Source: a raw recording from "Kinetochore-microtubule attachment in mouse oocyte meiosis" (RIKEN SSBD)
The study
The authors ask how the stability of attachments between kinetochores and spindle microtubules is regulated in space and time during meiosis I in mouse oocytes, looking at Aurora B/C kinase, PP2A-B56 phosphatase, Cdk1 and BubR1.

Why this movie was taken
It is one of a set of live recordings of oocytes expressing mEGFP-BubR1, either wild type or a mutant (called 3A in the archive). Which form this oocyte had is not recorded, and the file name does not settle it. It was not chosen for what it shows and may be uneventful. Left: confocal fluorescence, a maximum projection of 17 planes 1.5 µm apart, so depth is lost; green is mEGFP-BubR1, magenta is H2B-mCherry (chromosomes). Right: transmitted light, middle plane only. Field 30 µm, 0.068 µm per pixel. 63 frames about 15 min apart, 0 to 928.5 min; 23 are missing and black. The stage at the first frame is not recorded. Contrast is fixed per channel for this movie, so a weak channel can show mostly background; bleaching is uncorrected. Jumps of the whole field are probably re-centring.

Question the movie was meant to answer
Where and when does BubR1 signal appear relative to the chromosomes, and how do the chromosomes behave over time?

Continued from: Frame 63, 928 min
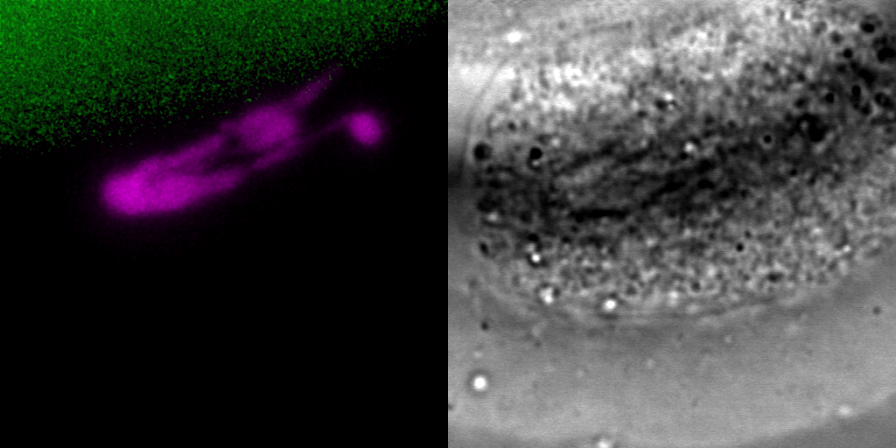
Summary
This mouse oocyte left prophase arrest within 30 min: its germinal vesicle broke down and its chromatin condensed, as expected when Cdk1 activity rises. By 105 min bivalents were separate and mEGFP-BubR1 marked their kinetochores. Unlabelled microtubules then probably built a bipolar spindle, because by 210 min many bivalents were stretched between opposed kinetochores. They gathered into a ragged band by 285–329 min, while a few stayed near the poles, and the spindle drew nearer the cortex by 434 min.

Homologues separated between 434 and 449 min, although at least one bivalent had been far from the band at 434 min. This separation probably followed APC activation and cohesin cleavage. A cleft between the sets at 449 min became a notch at 464 min and a furrow at 479 min, leaving one chromosome set in a rounded lobe, probably the first polar body. There the chromosomes regained BubR1 spots by 554 min, then stretched to about 24 µm by 794 min without forming a plate and lengthened little more through 854 min. The lobe gradually lost diffuse BubR1, probably lysed by 899 min and was inert at 928 min. The partner set's later fate was not seen.

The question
Partly answered. BubR1 showed no discrete spots at 0 or 30 min, marked kinetochores at bivalent ends and edges by 105 min, and stayed bright on stretched bivalents at 210 min. By 329 min it had dimmed on most central bivalents but remained strong on a polar one. At 434 min an unaligned bivalent still carried it; at 449–464 min no clear spots remained. A second, diffuse pool filled the granule-free spindle region in prometaphase, was strong in the half-spindles by 434 min, and lay around the separated sets in anaphase; whether it binds the spindle or fills organelle-free space is unknown. Spots reappeared in the lobe at 554 min, lasted to 599 min, and were then lost in diffuse signal. Bivalents bi-oriented, aligned incompletely and separated. Cropping, projected depth and uncorrected bleaching prevent counting segregation errors or quantifying kinetochore loss exactly. The BubR1 form and its effect on attachment stability cannot be determined from this movie.

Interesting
1. Anaphase began within 15 min of a BubR1-bearing bivalent lying far from the band (434–449 min). The checkpoint may tolerate a few unaligned bivalents (PMC3898714), although a single bivalent can sustain it in half-size oocytes (PMC3220673). Timing is clear, cause uncertain. Mad2 imaging, a securin reporter and chromosome counts would test whether the signal was weak and segregation wrong.

2. The polar body was 27–33 µm wide where it could be measured, and its long axis left the field. Control widths are about 41–43% of oocyte diameter (PMC7341875), so this width may be normal; an enlarged volume is possible but unproven. Early furrowing with the spindle still inside the oocyte enlarges polar bodies in other work (PMC7341875). Low confidence, since the whole cell was never in view. Whole-oocyte imaging with tubulin and actin markers, comparing wild type and 3A, would test this.

3. The lobe's chromosomes regained BubR1 spots, then stretched without alignment or completed separation (554–854 min), while the lobe's diffuse BubR1 fell and its neighbour's did not. This suggests attempted meiosis II with poorly balanced attachments in a failing cell; low to moderate confidence, as cytoplasmic flow could stretch them. Tubulin and kinetochore labels, a Cdk1 sensor and nocodazole would test it, with lower illumination checking whether imaging caused the lysis.

